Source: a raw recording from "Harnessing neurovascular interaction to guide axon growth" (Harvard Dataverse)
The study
The authors grow microvessels from human brain endothelial cells (hCMEC/D3, unlabelled) and GFP-labelled human brain pericytes in a collagen/hyaluronan hydrogel inside a microfluidic device, and test their barrier function, among other properties. No neurons are described in this assay.

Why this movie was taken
It is one of many fields recorded for the barrier assay. 4-kDa FITC-dextran is perfused through the gel, outside the vessels, and several stage positions are imaged in turn. The file name indicates static culture (grown without flow) and names no thrombin, the barrier-disrupting treatment used in other recordings. Day 5 per the paper; pump rate unrecorded. Grey is 488 nm fluorescence: GFP and dextran share this channel, so GFP cells and dye cannot be separated by colour; places the dye does not enter would look darker than their surroundings. Single confocal plane, 0.82 µm/pixel (about 630 µm across), 72 frames 60 s apart: frames 1-60 cover 0-59.0 min and, after a pause, frames 61-72 cover 65.4-76.4 min. Time 0 is the first frame; perfusion onset is unrecorded. Smoothed, fixed contrast, gamma 0.7, not registered, so drift can move cells or take them out of plane. The field was not selected and need not contain a lumen.

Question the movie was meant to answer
How does dextran fluorescence change over time in the gel, and does it change inside any cells or vessel lumens in this plane?

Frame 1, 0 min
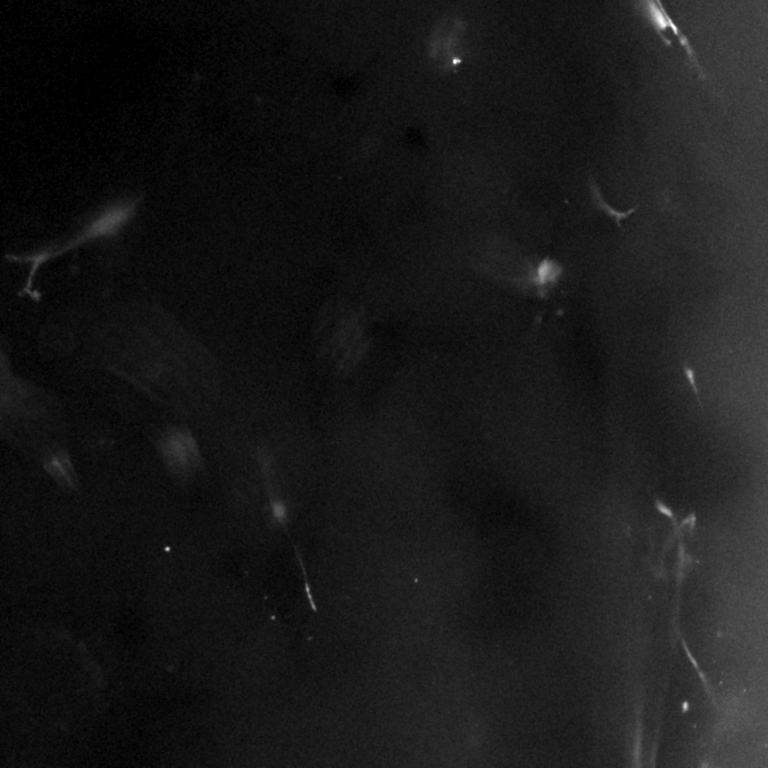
The gel holds two human brain cell types: unlabelled endothelial cells, which can assemble into hollow microvessels, and GFP pericytes, which in vivo wrap capillaries and help stabilise them. Brain endothelium normally restricts small hydrophilic solutes by sealing cell borders with tight junctions and keeping transcytosis low. The assay tests this from the outside: 4-kDa dextran spreads through the hydrogel pores, and a sealed lumen should stay darker than the surrounding gel, while a leaky one should fill.

Dextran has probably begun to arrive, because the gel has a diffuse signal that is strongest along one flank and fades across the field, as expected if dye enters from that side; with perfusion onset unknown and no dye-free frame, some of this could be background. The bright, branched or spindle-shaped cells are most likely pericytes, already spread in the matrix: one ends in a forked process, another extends a long thin one, and a branched cluster lies nearer the brighter flank. Blurred bodies are probably cells above or below the plane. Several soft dark patches could be dye-excluding cells or vessels, or uneven illumination, but none has a wall-bounded outline, so no lumen can be identified yet and barrier function cannot be judged.

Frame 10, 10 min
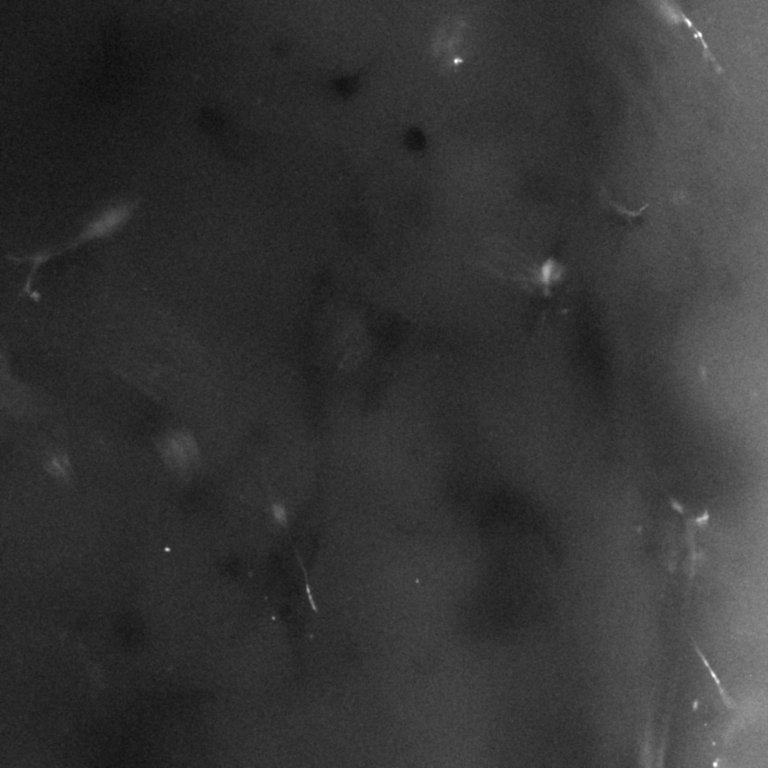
Dextran is now clearly entering the gel: the diffuse signal rises steadily, most strongly along the already brighter flank but also on the far side. A 4-kDa dextran typically diffuses a few hundred micrometres through an open hydrogel in ten minutes, so diffusion could account for this, perhaps aided by flow.

The incoming dye reveals what excludes it. Two compact, roughly 20-µm bodies now stand out sharply as dark silhouettes, at a little under half the brightness of the gel around them, so they are probably intact unlabelled cells, likely endothelial. The broader dark zones also brighten, roughly in proportion to their surroundings; they could be cell clusters, vessels just off-plane or shading. None shows a lumen wall, and out-of-focus dye may explain their brightening, so leakage cannot be inferred.

The pericyte-like cells near the brighter flank shift together about 10 µm toward it, while those on the far side stay put. Local gel deformation, perhaps from perfusion pressure, fits this better than migration or uniform stage drift. A small spindle there loses half its brightness in the first two to three minutes, before the dye around it has risen, so it is probably leaving focus as the gel moves.

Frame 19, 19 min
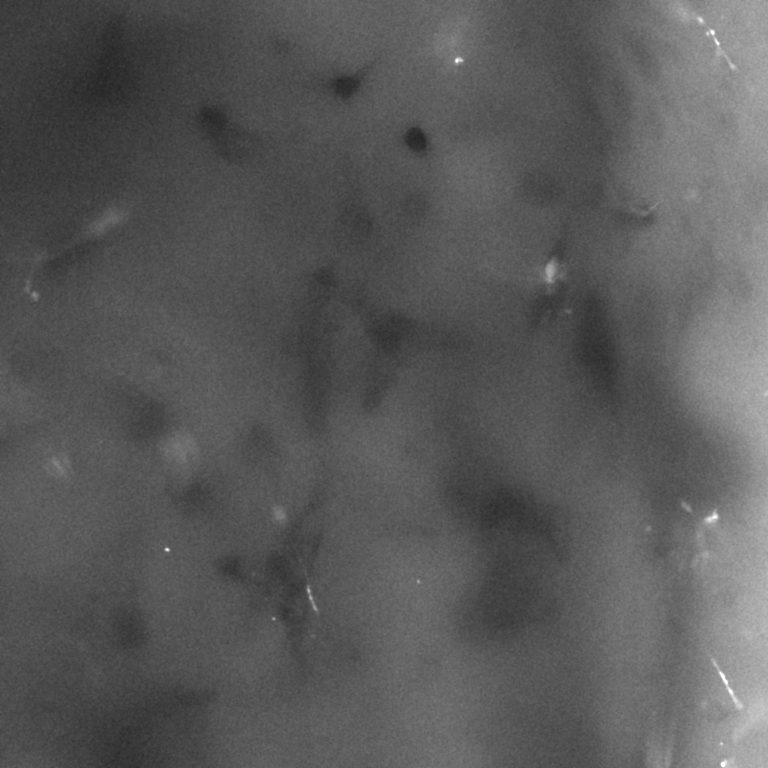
Dextran is loading the gel faster than before: the signal in the interior and on the far side more than doubles over these nine minutes, so the dye is spreading well through the matrix. The stronger background reveals more of what excludes it: one compact dark cell now shows a tapering process, and elongated, branching silhouettes emerge mid-field and around the lower thin process. These are probably spread cells, perhaps endothelial cells joined into cords, becoming visible rather than newly growing. None has a resolvable wall around an interior, and the broad dark zones brighten but stay darker than their surroundings, so barrier function still cannot be judged.

The small forked cell near the flank now shows a dark body beneath its fading bright process, so a GFP pericyte probably excludes dextran too. Darkness alone therefore does not identify endothelial cells, weakening my earlier assignment. On the far side, the larger forked cell also loses contrast, and a dark band appears just beside its still faintly bright process; this could be its own wider cytoplasm or a neighbouring unlabelled cell.

Cells near the brighter flank move roughly another 7–8 µm toward it, the bright mid-flank cell only about 3, and far-side cells hardly at all. This graded displacement supports continuing gel deformation.

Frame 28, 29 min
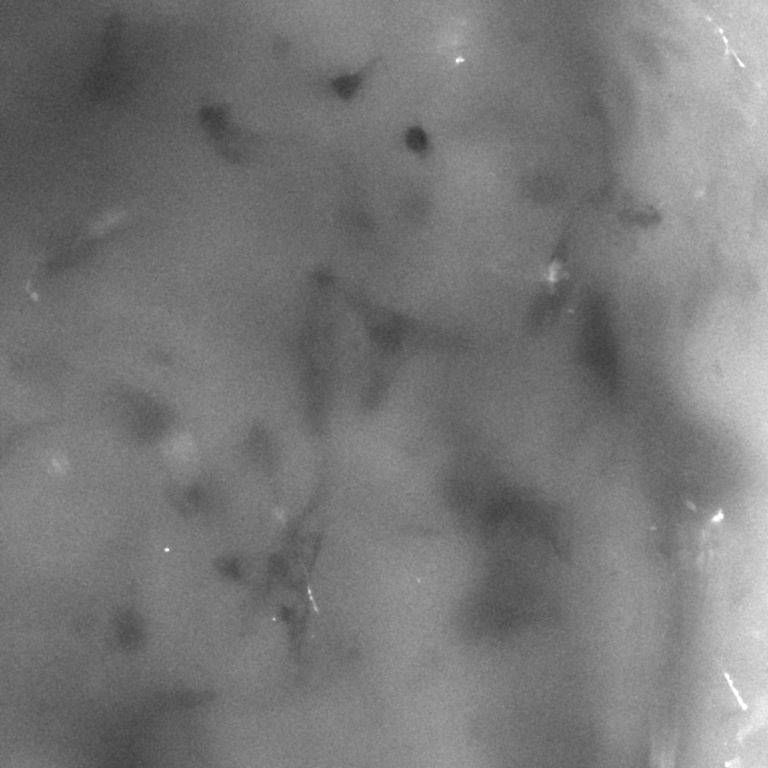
Dextran continues to fill the matrix at nearly the same brisk pace, and the far side is now clearly brighter, so dye is still spreading beyond the loaded flank. The two compact cells remain sharp, dark silhouettes, which suggests their membranes still exclude dextran. They brighten only in proportion to the surrounding gel, as expected from dye above and below them.

Near the brighter flank, a small cell that showed a bright forked process now appears as a dark body with that process almost lost. A faint dark spot also emerges in the bright gel where the faded spindle should now lie if it moved with its neighbours. On the far side, the dark band at the base of the larger forked cell widens, but the cell's body still glows. These are probably GFP pericytes whose weak signal is being overtaken by the dye they exclude, though drift out of focus may contribute.

The mid-field silhouettes look more continuous, with thin arms linking elongated bodies, as expected for connected cells or cords. No interior is bounded by walls, so leakage into a lumen still cannot be tested.

Flank cells move only about 4–6 µm farther outward, while far-side cells stay put, so gel deformation is probably slowing.

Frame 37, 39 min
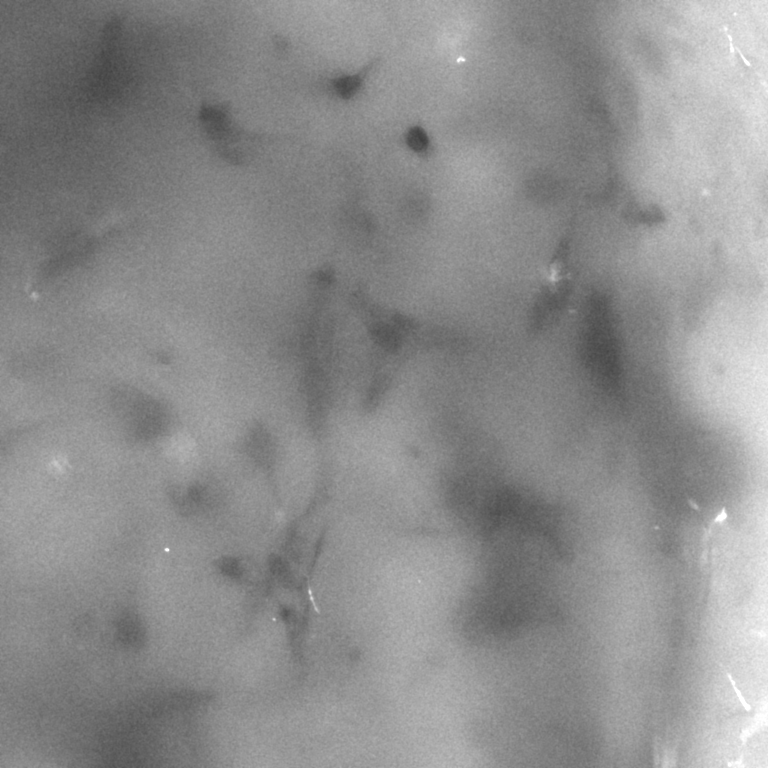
The matrix is still taking up dextran with no jump, so delivery continues. The interior and far side each brighten by nearly a third, while the loaded flank gains only about 16%. Spreading dye is therefore evening out the gradient, but the flank remains brightest.

After about 36 minutes, the two compact cells are still crisp and dark, at roughly half the brightness of the gel around them. Dye entering through damaged membranes would have erased that contrast, so their membranes are probably intact. This shows cellular exclusion, not a sealed endothelium. The broad dark zones brighten yet remain darker than their surroundings, and no wall encloses an interior, so leakage into a lumen remains untested.

The far-side forked cell's process and several blurred GFP-like bodies now barely stand out. Rising dye background probably masks them, though slight defocus or bleaching could contribute. Flank cells creep another 3 µm or so outward while interior cells hardly move, so gel deformation continues slowly rather than having stopped.

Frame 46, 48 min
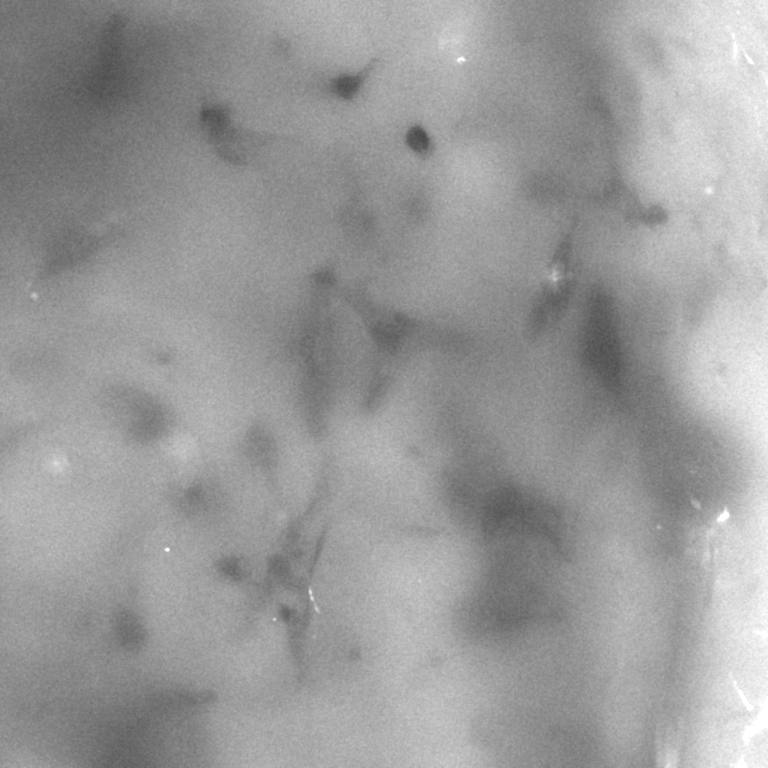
Dextran loading is slowing: the interior and far side brighten by about 15–17% over these nine minutes, roughly two-thirds of the previous gain, with no jump. The flank is still brightest but gains only about 8%, so the dye gradient driving diffusion keeps flattening.

The two compact cells remain crisp and dark, so they still show no sign of taking up dye. The broad mid-field dark zone also stays darker than its surroundings, with a curved edge along part of it. That could be the border of a spread cell or cord, but it encloses no walled interior, so lumen leakage remains untestable.

Meanwhile the far-side forked cell's once-bright body sinks into the background and its dark outline broadens, while the small bright tip of its process stays sharp. This favours rising dye around a cell that excludes it over simple loss of focus or bleaching, although a slight focal shift may add to it. Flank cells move about another 2 µm outward while interior cells hold position, consistent with slow residual gel deformation.

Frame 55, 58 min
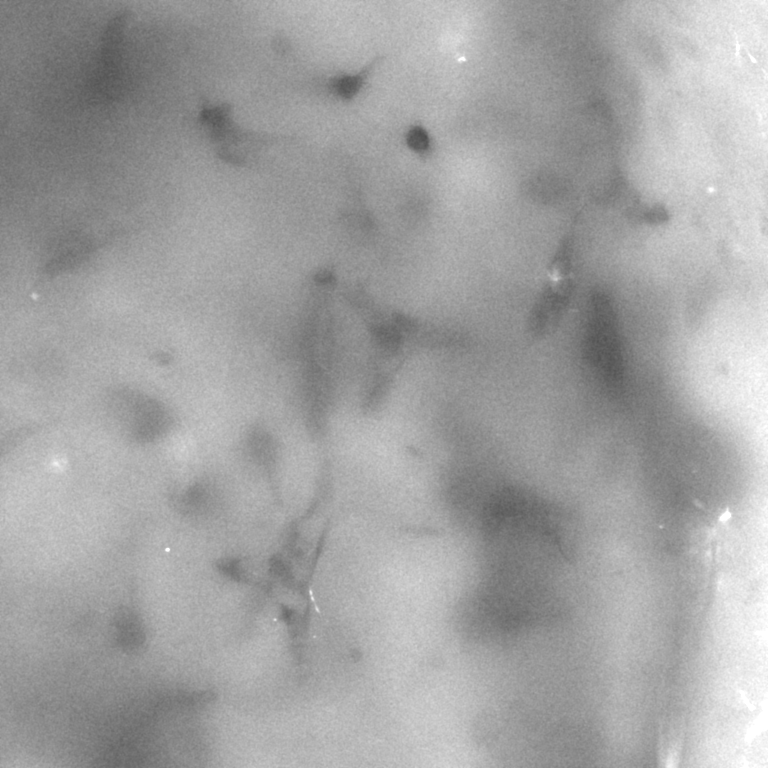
Dextran loading slows further: the interior and far side gain about 9–10% over these nine minutes, against 15–17% in the previous nine, and the flank only about 3%. The loaded flank is still brightest, so the gradient has flattened without disappearing.

Both compact cells remain sharply outlined, and each stays at about half the brightness of the nearby matrix. They lighten only as much as the gel does, which out-of-plane dye explains without any uptake.

Thin dark strands between the lower branching cells are easier to trace, probably existing processes rather than new growth, helped by the brighter background or a small focal shift. The curved border in the broad mid-field dark zone now includes a thin, tapering line, more like a cell process than a vessel wall. With no enclosed lumen, leakage remains untestable.

Flank cells move only about 1.5–2 µm farther outward and interior cells less than 1 µm, so gel deformation has nearly stopped.

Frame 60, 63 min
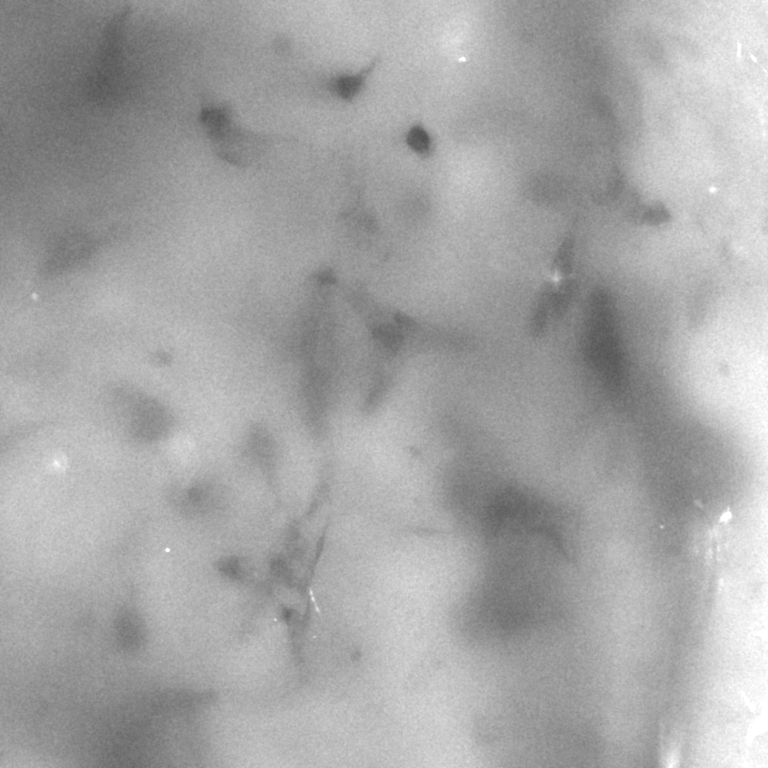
Dextran is still loading slowly. This is a short interval, about 54 to 59 min, ending just before the recording pause, and the interior and far side gain only about 4% with no jump. The loaded flank brightens by about 1% and remains brightest, so the gradient is shallow but persists.

The compact cells stay dark and crisp, and their contrast with the gel is unchanged. This fits continued dye exclusion by intact membranes.

In the broad mid-field dark zone, the curved border looks slightly clearer as a tapering, claw-like projection, and a short, thin strand beside it remains visible. These are probably processes of a spread cell, not newly grown ones. Neither encloses a lumen, so leakage remains untestable.

Flank cells move less than 1 µm and interior cells hardly at all, so gel deformation is nearly finished.

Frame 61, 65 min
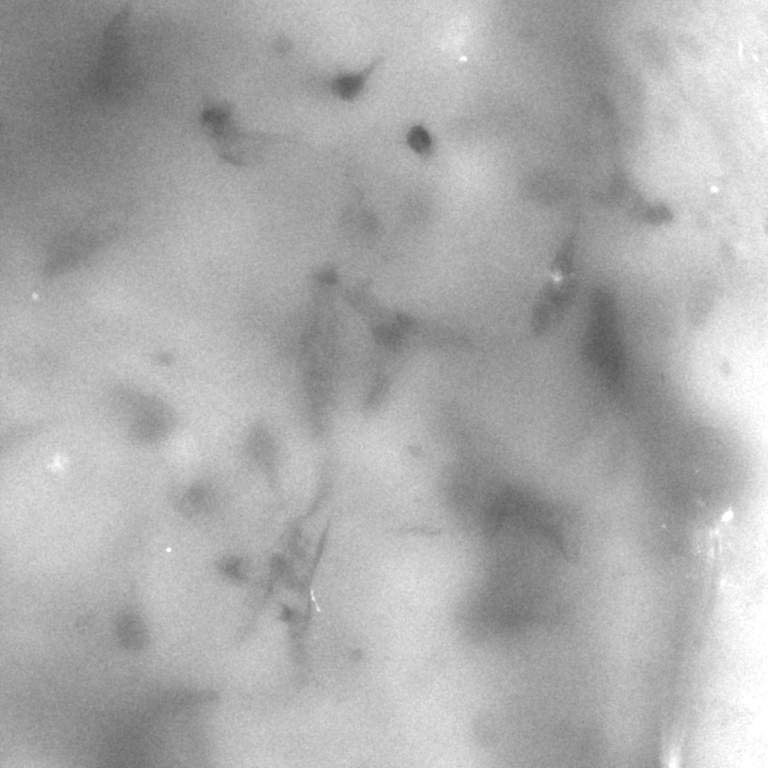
The gel and its cells change little across the recording pause of about 6 minutes, from 59 to 65 min. The interior and far side look about 6% brighter and the loaded flank is still brightest. Residual dextran spreading probably explains only part of this: a neighbouring field recorded on the same schedule steps up by the same 6% and then stays flat, so restarting the acquisition may have added to it.

Dark strands in the lower branching cells become more continuous, and the thin process trailing from the upper far-side cell sharpens. The claw-like projection in the mid-field dark zone changes outline and tiny bright points by the branching cells fade. Such mixed changes fit a small refocus at restart better than process growth or retraction. The rounder compact cell stays dark; its slightly lighter interior can also come from focus, so dye uptake is not shown.

Flank cells sit about 1.5–2 µm and far-side cells about 0.5–1 µm farther along the same direction. The shared part suggests stage repositioning; the extra micrometre at the flank fits slight residual gel deformation. No walled lumen appears, so leakage remains untestable.

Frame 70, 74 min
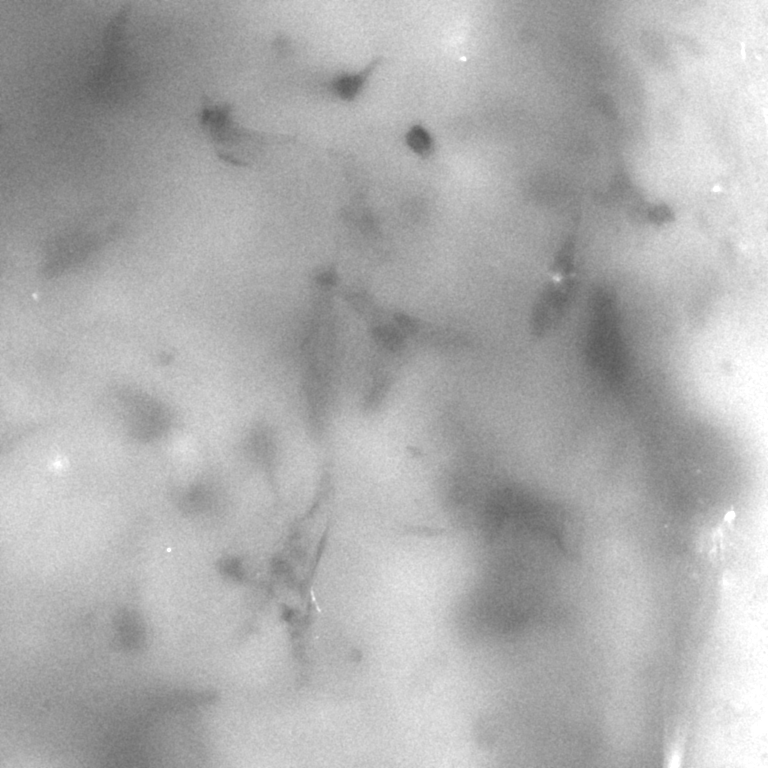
Dextran in the gel stays near a slowly changing distribution: over these roughly nine minutes the interior and far side gain only about 2% and the flank remains brightest, so the gradient persists while dye spreads only slowly.

The two compact cells remain dark and crisp, with no progressive filling, consistent with intact membranes. The upper far-side cell's curved edge and thin process sharpen, as does the claw-like projection, while parts of the lower branching cells soften. These mixed changes fit a small focal drift better than growth or retraction.

Flank cells move about 1–2 µm outward while far-side cells stay put, so slight local gel deformation probably continues.

No walled lumen appears, so endothelial leakage remains untested here.

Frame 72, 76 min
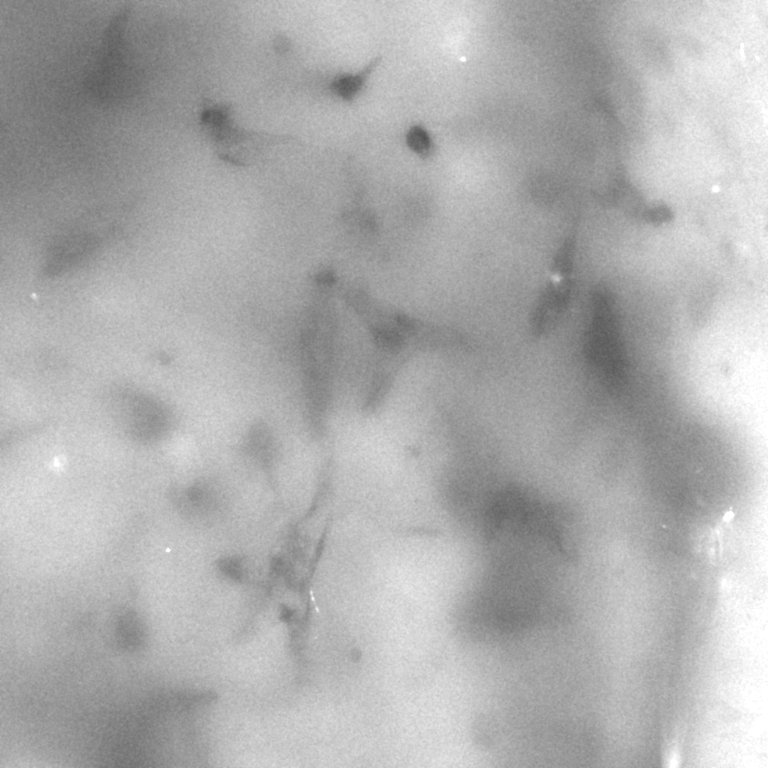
The gel and its cells barely change over these last two minutes. Dextran shows no further gain in the interior and the flank stays brightest, so the matrix holds a shallow, slowly changing gradient. The compact cells remain dark, and the rounder one's paler centre is as likely focus as uptake. The upper far-side cell's curved edge softens while arms of the mid-field branching cells look smoother, again fitting a small focal drift better than remodelling.

In the last minute, structures across the whole field, far side included, slip back by up to about 1 µm together. A neighbouring field shifts the same way at the same moment, so this is stage jitter, not recoil of the gel. Relative to the far side, flank cells still sit about 1 µm farther outward than at 65 min.

Over the whole recording, dextran filled half of the interior's final rise by about 25 min and four-fifths by 45 min, then slowed, while intact-looking cells stayed darker than the matrix, consistent with membranes that exclude it. No wall-bounded lumen ever appeared, so this field shows cellular exclusion but cannot tell whether endothelial junctions seal or leak.

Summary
Brain endothelial cells and GFP pericytes share a porous hydrogel through which 4-kDa dextran spreads, while intact membranes should keep it out of cells. At 0 min the signal was low, strongest along one flank, and bright branched cells, probably pericytes, stood out. Dextran then loaded the gel, fastest in the interior between about 10 and 27 min. By 9 min two compact cells appeared as sharp dark silhouettes, and by 18–27 min elongated, linked cells emerged in the same way, probably already present and revealed by dye around them. Some GFP-like cells turned dark as the background overtook them. The interior reached half of its final rise by about 25 min, four-fifths by 45 min and nine-tenths by 59 min, and changed little from 65 to 76 min, though the flank stayed brightest. The compact cells remained dark throughout, at a steady 45–50% of the surrounding signal, consistent with intact membranes.

Cells near the loaded flank moved roughly 30 µm toward it, mostly in the first 30 min, while far-side cells barely moved, suggesting local gel deformation. Late changes in fine processes fit focal drift better than remodelling.

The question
The movie answers this partly. For the gel, the answer is clear in relative terms: fluorescence rises strongly from 0 to 27 min, more slowly to 59 min, and by only about 2% in the interior between 65 and 76 min. A step of about 6% across the pause also occurs in a neighbouring field that is flat afterwards, so part of it may come from restarting the acquisition. The flank loads earlier and levels off; no more than about 5% of it reaches the display limit. These are not calibrated concentrations.

For cells, the two compact bodies show no convincing filling at 27, 45, 65 or 76 min: they brighten only in proportion to the gel. The rounder one's slightly paler centre could come from focus or dye outside the plane.

For lumens there is no answer. No frame shows a wall-bounded interior, and the broad dark zones lack resolved walls, so endothelial permeability cannot be inferred.

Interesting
1. The gel probably deforms during perfusion: flank cells move about 30 µm, the bright mid-flank cell about 12 µm, and far-side cells almost none. This could reflect pressure or swelling that strains cells and alters matrix porosity. Confidence is fairly high for deformation, low for its cause. Embedded beads tracked with and without pump flow, and with dye-free medium, would test it.

2. GFP-like cells invert contrast: a forked cell near the flank is mostly dark by 27 min, and the far-side forked cell by about 45 min, its body dimming in step with the dye while the tip of its process stays bright. Bright processes in a neighbouring field also fade as dark silhouettes appear beside them. Dye exclusion by weakly labelled pericytes is likely, so dark cells need not be endothelial. Confidence is moderate, because focus may contribute and the far-side dark body, wider than the bright process, could include an unlabelled neighbour. Spectrally separate dextran and an endothelial marker would test it.

3. Broad mid-field dark zones brighten in step with the matrix, holding at about 60% of its signal from roughly 15 to 76 min instead of catching up. A space filling slowly across a barrier should gain on its surroundings, so dye-excluding clusters, sealed off-plane vessels, denser gel that admits less dye or shading fit better. Confidence is low. Z-stacks with membrane and matrix labels, plus local photobleaching recovery, could distinguish these.

